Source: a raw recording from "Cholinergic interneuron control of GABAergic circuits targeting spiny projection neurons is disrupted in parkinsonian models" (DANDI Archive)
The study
The authors ask how striatal cholinergic interneurons, which release acetylcholine, act on GABAergic interneurons that regulate spiny projection neurons, and compare this circuit in healthy mice and mouse models of Parkinson's disease.

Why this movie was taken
It is one of many repeated trials made to measure electrically evoked acetylcholine release in control and model mice; it was not chosen for what it shows. This is a control mouse (male, C57BL/6; mouse 2, slice 3, field 3, trial 2), in a live 280 µm sagittal slice. GRAB-ACh3.0 is a membrane sensor that brightens when it binds extracellular acetylcholine. Left: fluorescence, fixed contrast. Right: dF/F against the 3 s before the pulse, from -20% (black) to +150% (white), more heavily smoothed. The scanned disc is 50 µm across (0.13 µm per displayed pixel); corners and central dot are unscanned. The clip has 171 frames, about 51 ms apart, from 0 to 8.734 s. One electrical pulse is logged at 4.95 s, from a bipolar electrode outside the field. Frames are smoothed over three (1-2-1), which blurs onset timing. Fine flicker is photon noise. Motion and bleaching are uncorrected; orientation may be rotated or mirrored. No cells are labelled. Any drug in this trial is not stated.

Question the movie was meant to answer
Does sensor fluorescence change around the electrical pulse, and if so when, where and for how long?

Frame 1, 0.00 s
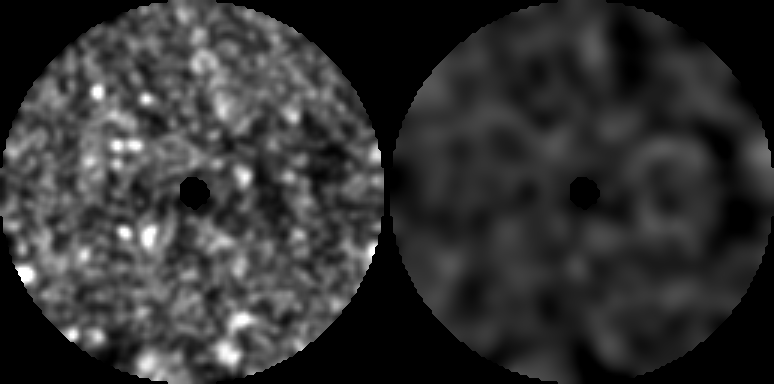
This is living striatal neuropil, a mesh of axons, dendrites and glial processes in which sparse cholinergic interneurons supply most of the acetylcholine through densely branched axons. In other slice work these neurons often fire spontaneously, and acetylcholinesterase breaks down what they release within milliseconds, so a low tone persists between larger events. Acetylcholine acts on nicotinic receptors, including those on some GABAergic interneurons and dopamine axons, and on muscarinic receptors, including those on spiny projection neurons. GRAB-ACh3.0, built on a muscarinic receptor, reports the transmitter reaching the outer membrane, not the firing itself. The pulse at 4.95 s will test how much acetylcholine these axons release when driven together, and how quickly the signal clears.

For now the tissue is at rest, almost five seconds before stimulation. Sensor-bearing membrane gives a grainy texture with brighter spots, perhaps sensor-rich processes or autofluorescent granules. The field averages about 7% above the reference level taken just before the pulse, so resting fluorescence starts slightly high, through unbleached sensor, a higher acetylcholine tone, or both. The faint ring, roughly 12 µm across, is soma-sized and lies near a sensor-poor area, so it could outline a cell body, but a single noisy frame cannot separate that from chance or slight movement. Steady dF/F would not mean acetylcholine is absent, because any constant tone is included in the baseline.

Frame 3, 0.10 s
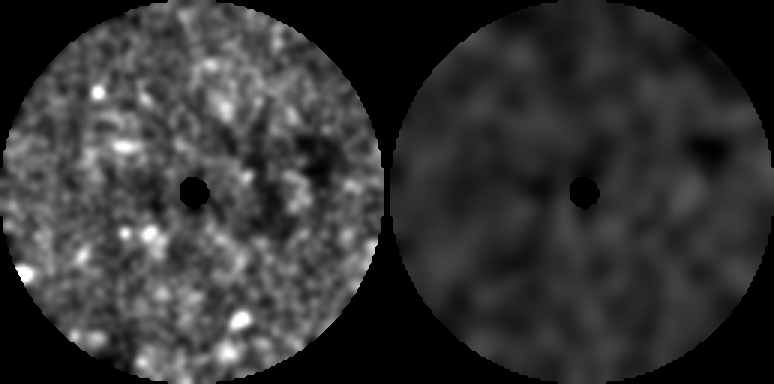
The neuropil stays at rest, with no acetylcholine transient that stands out from the flicker. The field average sits about 9% above the later reference level, evenly enough to be a raised starting baseline and not an event. Its faint patches rearrange from frame to frame instead of growing or spreading from a source, as a release event would be expected to do. The ring I suggested might outline a cell body is gone within about 50 ms, so it was most likely noise.

The brightest spots hold their positions, which makes them real structures, though still unidentified, and suggests little tissue movement so far. The sensor-poor area also persists, and could be a soma or another profile with little sensor membrane. The dark dF/F patch beside it is weak evidence for a local fall in acetylcholine, because dim baseline fluorescence exaggerates small fluctuations. Any spontaneous interneuron firing now is either too weak, too distant or too steady to show above this baseline.

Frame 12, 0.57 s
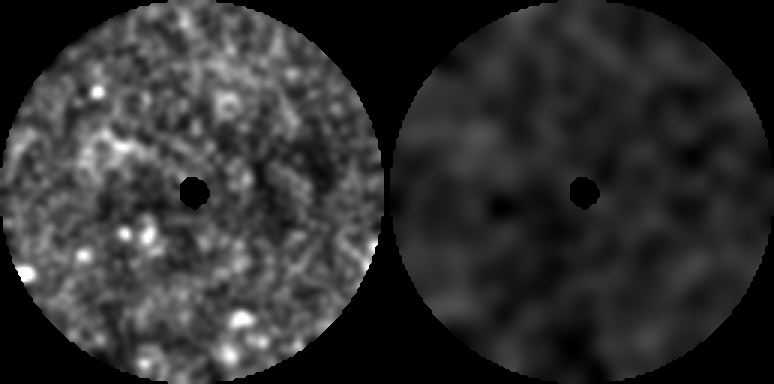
The neuropil remains at rest, and no acetylcholine release event can be separated from the flicker over this half second. One small patch rises slightly in dF/F at 0.41 s, then falls below its surroundings by 0.57 s. A reversal this quick in the same place, with no spread into neighbouring neuropil, points to photon noise rather than release. The dark patch beside the sensor-poor area also disappeared by the next frames, so it was not a lasting local fall in acetylcholine.

The field as a whole does dim, from about 9% above the later reference level at 0.10 s to about 5% by 0.57 s, several times the frame-to-frame flicker of the average. Early bleaching or another light-driven loss under the newly started scan is the likeliest cause, though a small fall in acetylcholine tone would look the same. The bright structures and the sensor-poor area keep their positions, so the tissue is stable enough for a larger evoked rise to be compared against the same membrane.

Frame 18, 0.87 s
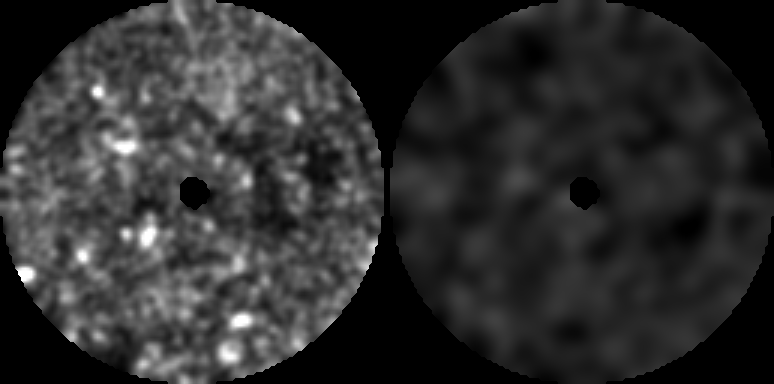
The neuropil is still at rest, with no acetylcholine release that stands out over these 0.3 s. The best local candidate is a faint dF/F rise beside the unscanned centre at 0.77 to 0.82 s, which is already fading at 0.87 s. It stays small and never spreads, and because the three-frame smoothing stretches a single noisy sample over neighbouring frames, its persistence is weak evidence for release. A faint band at 0.82 s resembles a process but is gone one frame later, so it is probably noise too.

The overall decline continues beneath this. The field average rises briefly to about 6% at 0.77 s, only about 2% above its falling trend, and is below 3% by 0.87 s. That small bump could be a weak spontaneous event shared across the field, but it is close to the largest fluctuations expected from flicker alone. The sensor-poor area now looks more like two dark profiles with a brighter strip between them. These could be neighbouring cell bodies or large processes separated by sensor-bearing membrane, though nothing here identifies them.

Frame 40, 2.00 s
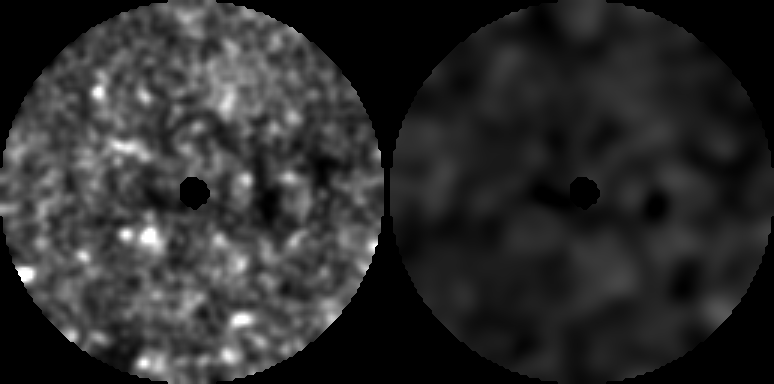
The neuropil stays at rest for another 1.1 s, with no acetylcholine release that outlasts the flicker. The clearest candidate, a small dF/F rise against the unscanned centre at 1.08 s, has become a dip by 1.23 s. In other work GRAB-ACh3.0 takes hundreds of milliseconds or longer to dim after acetylcholine leaves, so real release should have faded gradually instead of reversing. The small dark dF/F spots at 2.00 s, one of them over a sensor-poor profile, are probably noise on dim membrane, not pauses in cholinergic firing.

The early dimming has slowed: the field average goes only from about 3% above the reference level at 0.87 s to about 1% at 2.00 s, after losing some 6% in the first second. A fast loss that levels off is typical of sensor bleaching at the start of scanning, and other control fields from this study begin the same way, so a settling acetylcholine tone is the less likely cause. The two sensor-poor profiles and the strip between them reappear repeatedly, which supports real structure, though still unidentified. Cholinergic interneurons may still be firing, with their steady tone hidden in the baseline.

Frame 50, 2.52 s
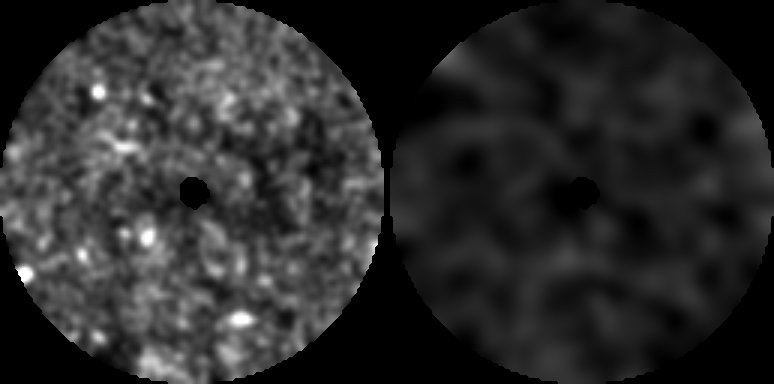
The neuropil remains at rest, with no acetylcholine release that outlasts or spreads beyond the flicker. The most structured change is a faint dF/F streak over one of the sensor-poor profiles at 2.36 to 2.41 s, where the dark area also looks partly filled in. It is gone by 2.52 s, sooner than this sensor would be expected to dim after real release, so noise on dim membrane or a slight shift of the tissue is more likely.

A dip beside the unscanned centre lasts longer, from 2.36 to 2.52 s, but it is only a few micrometres wide and borders missing data. A pause in cholinergic firing should lower acetylcholine more broadly, since their axons overlap densely, so this is poor evidence for one.

These frames now belong to the dF/F reference period, so an average near zero is partly built in. The lack of a coherent rise or fall is the more useful sign that any acetylcholine tone is steady.

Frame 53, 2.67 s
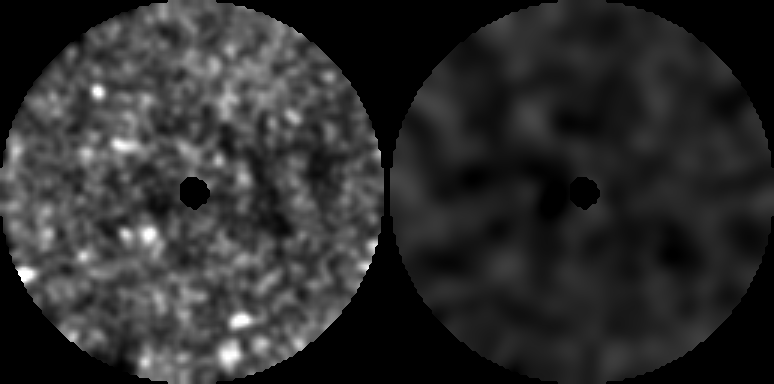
The neuropil is still at rest, with no coherent acetylcholine rise or fall in these 0.15 s. A broad dF/F arc at 2.52 to 2.57 s resembles a cell outline but is lost by 2.62 s, too quickly for this sensor's usual dimming after release, so it is probably chance alignment of noise, like the earlier ring.

The dip beside the unscanned centre shifts and weakens, then deepens again at 2.67 s. That waxing and waning over dim membrane further weakens the case for a pause in cholinergic firing, which should affect the surrounding neuropil too. A small spot near the field's edge stands out from 2.57 s, but dF/F shows no clear matching rise spreading from it. It may be a bright structure fluctuating or shifting slightly in focus. The other bright structures and the sensor-poor profiles hold their places, so the tissue remains largely stable.

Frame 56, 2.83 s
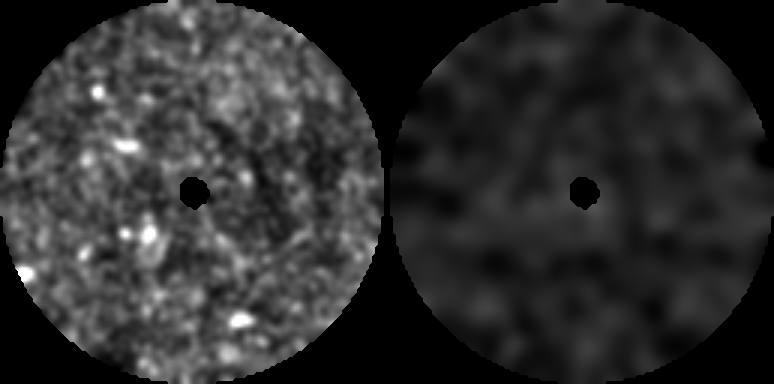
The neuropil remains at rest, with no acetylcholine rise or fall that holds together across the field. The dip beside the unscanned centre, present on and off since 2.36 s, shrinks at 2.72 s and is essentially gone by 2.83 s, when that membrane sits at or slightly above its surroundings. The nearby neuropil shows no shared recovery, as might be expected if cholinergic axons were resuming release after a pause, so noise on dim membrane remains the better reading.

A bright spot near the field's edge, prominent at 2.67 s, dims by 2.83 s while its brighter neighbour stays steady. Photon noise or a small focus change affecting one structure could explain this, and dF/F shows no matching spread of transmitter. The two sensor-poor profiles persist, so the tissue is still broadly stable. Any acetylcholine tone remains hidden in the baseline.

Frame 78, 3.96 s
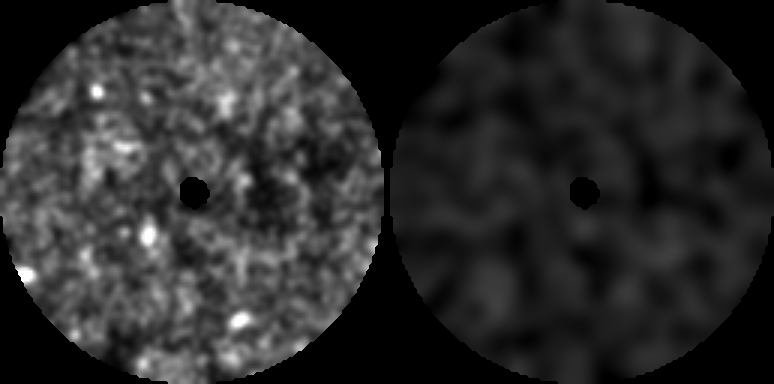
The neuropil stays at rest through another 1.1 s, with no acetylcholine release or pause that holds together across the field. The deepest dF/F dips, at 3.03 s and 3.75 s, lie in different places and each is lost by the next moment shown, so they are better explained by noise than by cholinergic axons falling silent.

The tissue itself holds still. One elongated bright structure looks thinner and one sensor-poor profile broader in some single frames after 3.60 s, but averaged over successive frames both keep their outlines and positions, with sideways drift below about 0.1 µm. The changes are therefore photon noise and not a detectable shift in focus. About a second before the pulse, the average signal lies within about 1% of the reference level, with any acetylcholine tone folded into the baseline.

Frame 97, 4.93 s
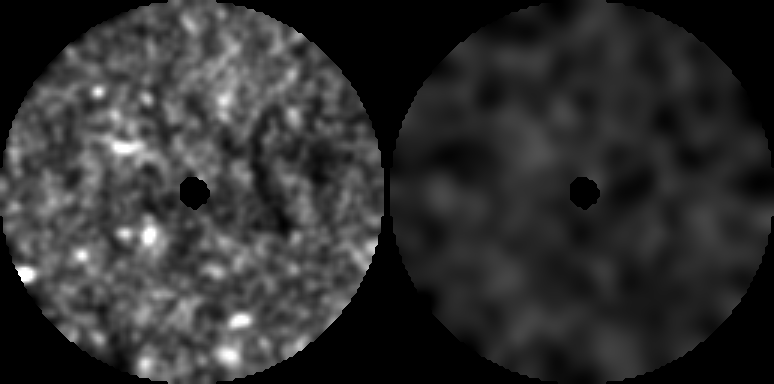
The neuropil stays at rest through most of this last second before the pulse, with no local dF/F patch lasting or spreading as release would. At 4.93 s, though, dF/F lifts across much of the field: the average is about 4% above the reference level, up nearly 6% from the frame before. That jump is several times the flicker of the field average, so it is a real change even though any single patch looks noisy. This frame is nominally about 20 ms before the pulse, but the three-frame smoothing mixes in the next sample, so the lift is probably the leading edge of evoked acetylcholine and not spontaneous firing.

The elongated bright structure and the curved edge of the sensor-poor area, distinct at 4.42 and 4.93 s, seem to come and go between frames, but noise alone could do this to dim detail. The bright structures hold their places, so the baseline is steady enough to judge a field-wide response.

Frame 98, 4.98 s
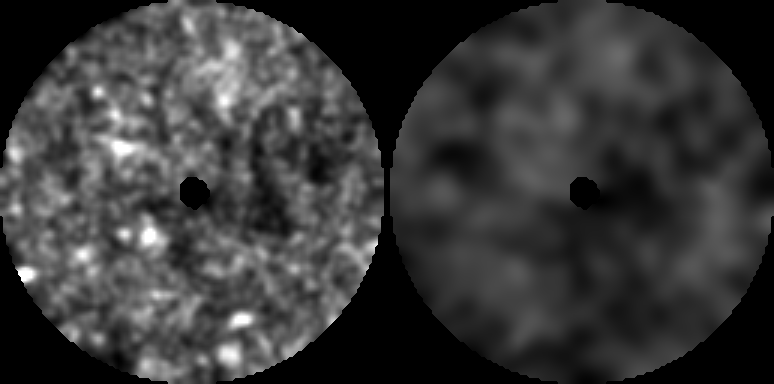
Cholinergic axons are releasing acetylcholine in response to the pulse, logged about 30 ms earlier. The lift at 4.93 s continues as a steep rise, with dF/F now averaging about 14% across the field, far outside the resting flicker, which supports reading that lift as the evoked response spread backward by smoothing. In other work, an electrical pulse triggers axonal calcium entry and vesicle release within milliseconds. The pulse probably excites cholinergic axons directly, but it may also recruit glutamatergic inputs that excite the interneurons, and the sensor cannot separate these routes.

The neuropil brightens in many areas at once, as expected if many overlapping axons were recruited together rather than one site feeding outward diffusion. Membrane between the unscanned centre and the sensor-poor profiles stays low. That dip was already present before the pulse, and noise over dim membrane explains it better than a local loss of acetylcholine.

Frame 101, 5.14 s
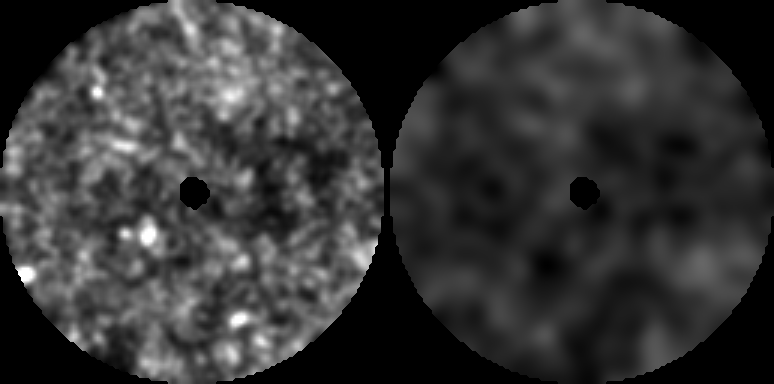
The cholinergic axons' evoked acetylcholine signal has peaked and is already clearing. dF/F averages about 16% across the field at 5.03 s, within roughly 100 ms of the logged pulse, then falls to 13% at 5.09 s and 10% at 5.14 s. Resting flicker of this average is only about 1%, so even the last value is a clear response. A decline spread over successive frames also separates it from a momentary electrical artefact. In other slice work acetylcholinesterase limits how long such signals last (PMC13449880), so this fall probably combines breakdown of acetylcholine, diffusion and unbinding from the sensor.

The response is broad but uneven. Most of the neuropil brightens, yet one patch near the field's edge, beyond the sensor-poor profiles, reaches nearly 40% at 5.09 s, and another on the opposite side of the profiles approaches 50% at 5.03 s. Membrane around the dim profiles and toward one neighbouring edge changes much less. Denser release sites, more functional surface sensor, or less unresponsive background could each make a patch stronger, and these frames cannot tell them apart.

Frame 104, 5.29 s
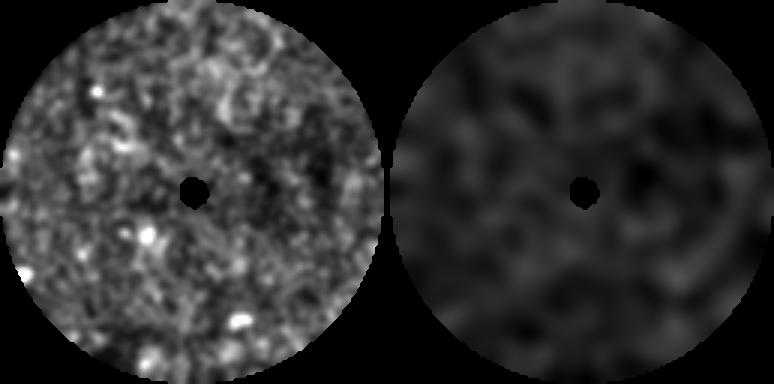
The neuropil is still clearing evoked acetylcholine, and the signal keeps falling smoothly across the field. dF/F averages about 7% at 5.19 s and 4% at 5.29 s, about 340 ms after the pulse, so roughly three quarters of the response has gone and the remainder is still above flicker. The fall is near-exponential with a time constant of about 0.2 s. That sets an upper limit on how long the acetylcholine lasted, because the sensor's own unbinding contributes to the tail.

The strongest areas follow the same course. The patch beyond the sensor-poor profiles drops from about 19% at 5.19 s to near baseline at 5.29 s, thinning into a faint curved band as it sinks into the flicker. The patch on the opposite side of the profiles fades more slowly, from about 27% to 12%. These differences may reflect local clearance or release density, but areas this small are too noisy to rank reliably. The fading happens in place, with no front moving through the tissue, as expected when many release sites were active together.

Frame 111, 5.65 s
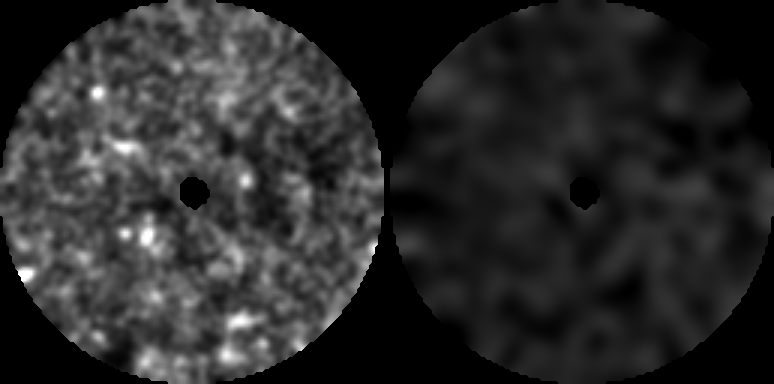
The neuropil returns to rest as the last of the evoked acetylcholine signal drains away. dF/F averages about 2.5% at 5.34 s and 1% at 5.45 s, and by about 5.65 s, 0.7 s after the pulse, the average can no longer be separated from its slowly falling baseline. The whole visible response therefore lasted roughly 0.6 to 0.7 s. No second rise follows, so there is no sign of delayed release or rebound firing large enough to register. The curved dF/F band breaks up from 5.34 s and bands with other shapes replace it, as expected once local signals have sunk into the noise.

The dip over the sensor-poor profiles broadens at 5.39 to 5.45 s, then fills in by 5.60 to 5.65 s. Cholinergic interneurons can pause after stimulation in other work, but a fall confined to dim membrane is poor evidence for that.

Between 5.45 and 5.55 s several bright structures dim or change outline in single frames, but their positions do not change, so noise is a sufficient explanation.

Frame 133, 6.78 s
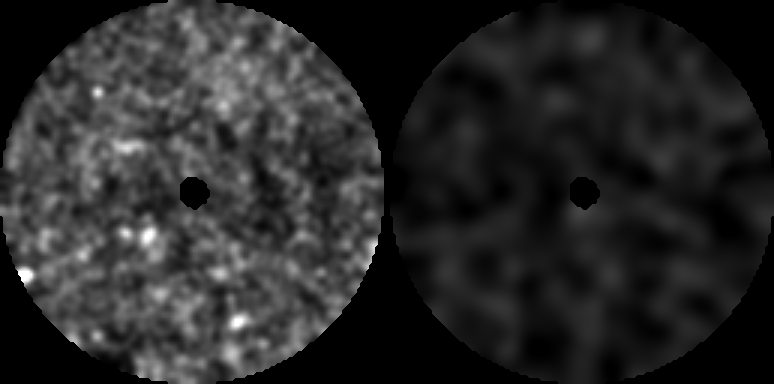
The neuropil is back at rest to about 1.8 s after the pulse, with no second acetylcholine rise after the evoked response. The field average drifts down by about 2% over this second, along the slow decline seen before the pulse, so bleaching accounts for it better than a pause in cholinergic firing, although a very small drop in tone could hide in that slope. The clearest local dF/F rise, a patch a few micrometres wide near the sensor-poor profiles at 5.86 s, is lost by 6.01 s without leaving a fading halo, unlike the evoked signal, so noise over dim membrane explains it better than release. The dips also keep relocating, which argues against a shared pause.

The sensor-poor area briefly looks branched at 6.22 s, and parts of its oblique arm can be traced from 6.01 to 6.58 s. Averaging earlier frames shows the same arm, so it is a real, fixed structure that single frames only sometimes resolve, perhaps an unlabelled dendrite or small vessel joining the area. The spot beside these profiles is also fixed, though it blends into the background at 6.78 s.

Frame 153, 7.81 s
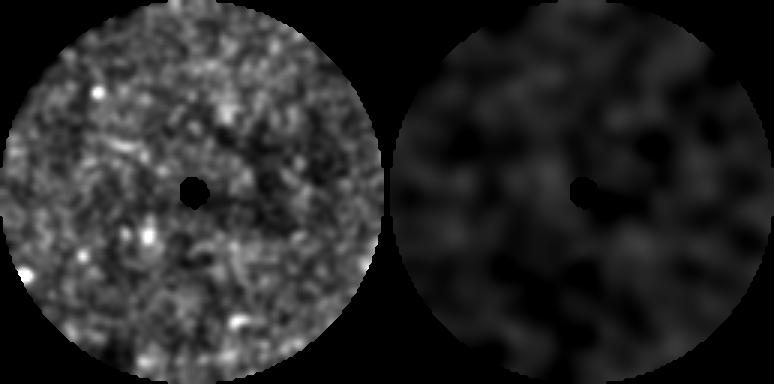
The neuropil stays at rest to almost 2.9 s after the pulse, with no acetylcholine rise or pause that stands out. The evoked response cleared long before this, so the stretch mainly rules out a late, sustained change in cholinergic tone. The field average keeps sinking slowly, by about 1%, which continues the bleaching-like drift.

The deepest dF/F dip at 7.66 s lies over the dim sensor-poor area. By 7.81 s dips lie beside the unscanned centre and also in neuropil on the opposite side of it, so they share no place and fit noise better than a local pause in cholinergic firing. The sensor-poor area shows its dark oblique arm again at 7.81 s, as around 6.22 s, in keeping with a fixed unlabelled process or small vessel. The elongated bright structure looks thin and curved in that frame, but it keeps its position, so noise is enough to explain it.

The spot beside the sensor-poor profiles shows at 7.14 and 7.66 s but is lost by 7.81 s. It stays in the same place through the recording so far, so it is a real small structure near the limit of visibility.

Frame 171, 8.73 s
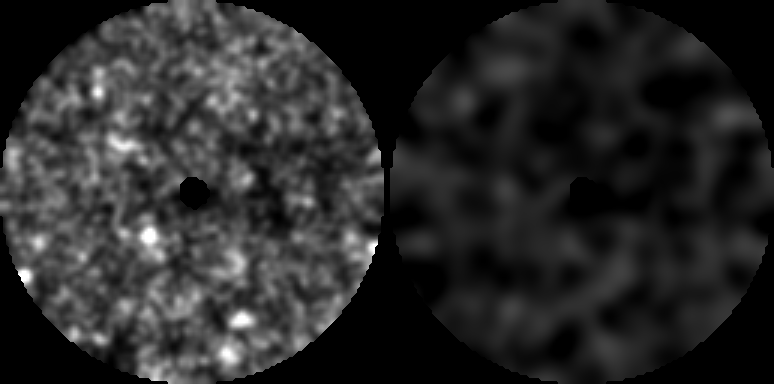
The neuropil ends the trial at rest, with no further acetylcholine rise or pause, about 3.8 s after the pulse. The field average lies 3 to 7% below the reference level, mostly the end of a slow decline that began at the start of scanning and so is probably bleaching. The dip beside the unscanned centre fills in by 7.96 s, gives way to a slight rise at 8.12 s, and returns at 8.27 and 8.73 s. Reversals this quick on dim membrane fit noise better than cholinergic axons pausing and resuming. The stronger patchiness at 8.73 s has no shared direction, and the last frame probably has fewer neighbours to average.

The sensor-poor area and bright structures end where they began. Its oblique arm is hard to trace in single frames here but remains in their average, so it is fixed, though its identity stays open.

Across the trial, one event stands out: a field-wide rise that begins at the pulse, peaks near 16% at about 5.03 s, falls with a time constant of about 0.2 s, and is gone by about 5.65 s. This is brief evoked acetylcholine release followed by quick clearance. It also shows that the sensor was working and that release was not abolished. Steady tone would remain hidden in the baseline.

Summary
Striatal cholinergic interneurons supply acetylcholine through dense, overlapping axons. In other slice work they often fire spontaneously, while acetylcholinesterase limits how long transmitter lasts (PMC13449880). A pulse that drives many axons together should briefly outpace clearance, and GRAB-ACh3.0 should then brighten across the neuropil and dim over hundreds of milliseconds.

That is what happened here. From 0 to about 4.9 s the neuropil was at rest: no rise or pause lasted or spread, and the field average only sank by about 10%, quickly at first and then slowly, probably through bleaching. With the pulse logged at 4.95 s, dF/F rose across most of the field, averaging about 14% at 4.98 s and about 16% at its peak near 5.03 s. It fell to 10% at 5.14 s and 4% at 5.29 s, and merged with the drifting baseline by about 5.65 s. Any single patch was noisy, but the shared rise was many times the flicker of the field average. No second rise or clear undershoot followed to 8.73 s. The tissue showed no measurable sideways drift or lasting focus change.

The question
Yes, sensor fluorescence changes around the pulse. When: the rise starts at the pulse within the limits of the three-frame smoothing, which spreads its first edge back to 4.93 s, and peaks within about 0.1 s. Where: about nine tenths of small areas across the field brighten together, unevenly. Two patches on either side of the sensor-poor profiles reach roughly 40 to 50%, while membrane around the profiles and toward one neighbouring edge changes little. How long: the signal halves about 0.2 s after its peak, decays with a time constant of about 0.23 s, and is gone in about 0.7 s. Three other control fields had the same time course but larger peaks, about 25 to 60%, so this response is small but typical in shape. The sensor's own kinetics lie within these times, so the acetylcholine itself may have been briefer.

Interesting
1. The response is weaker than in the three other control fields checked, including one from another slice of the same mouse. Fewer recruited axons, a distant electrode, less functional sensor or a partly effective drug could each explain it. I am confident of the size, but not of the cause. Varying pulse strength, checking the drug log and applying a saturating agonist would separate these.

2. The response is patchy at the scale of several micrometres. This could map release-site density, or only where functional surface sensor is plentiful. I am fairly confident of the unevenness, less so of individual patches in one trial. Averaging repeated trials and dividing by each area's response to a saturating agonist would test it.

3. Two sensor-poor profiles persist, and an oblique dark arm beside them appears in averages from every part of the movie. They could be unlabelled somata with a dendrite, or a small vessel. I am confident that they are fixed structures, but not of their identity. A depth stack with a cell fill or vessel dye would test this.

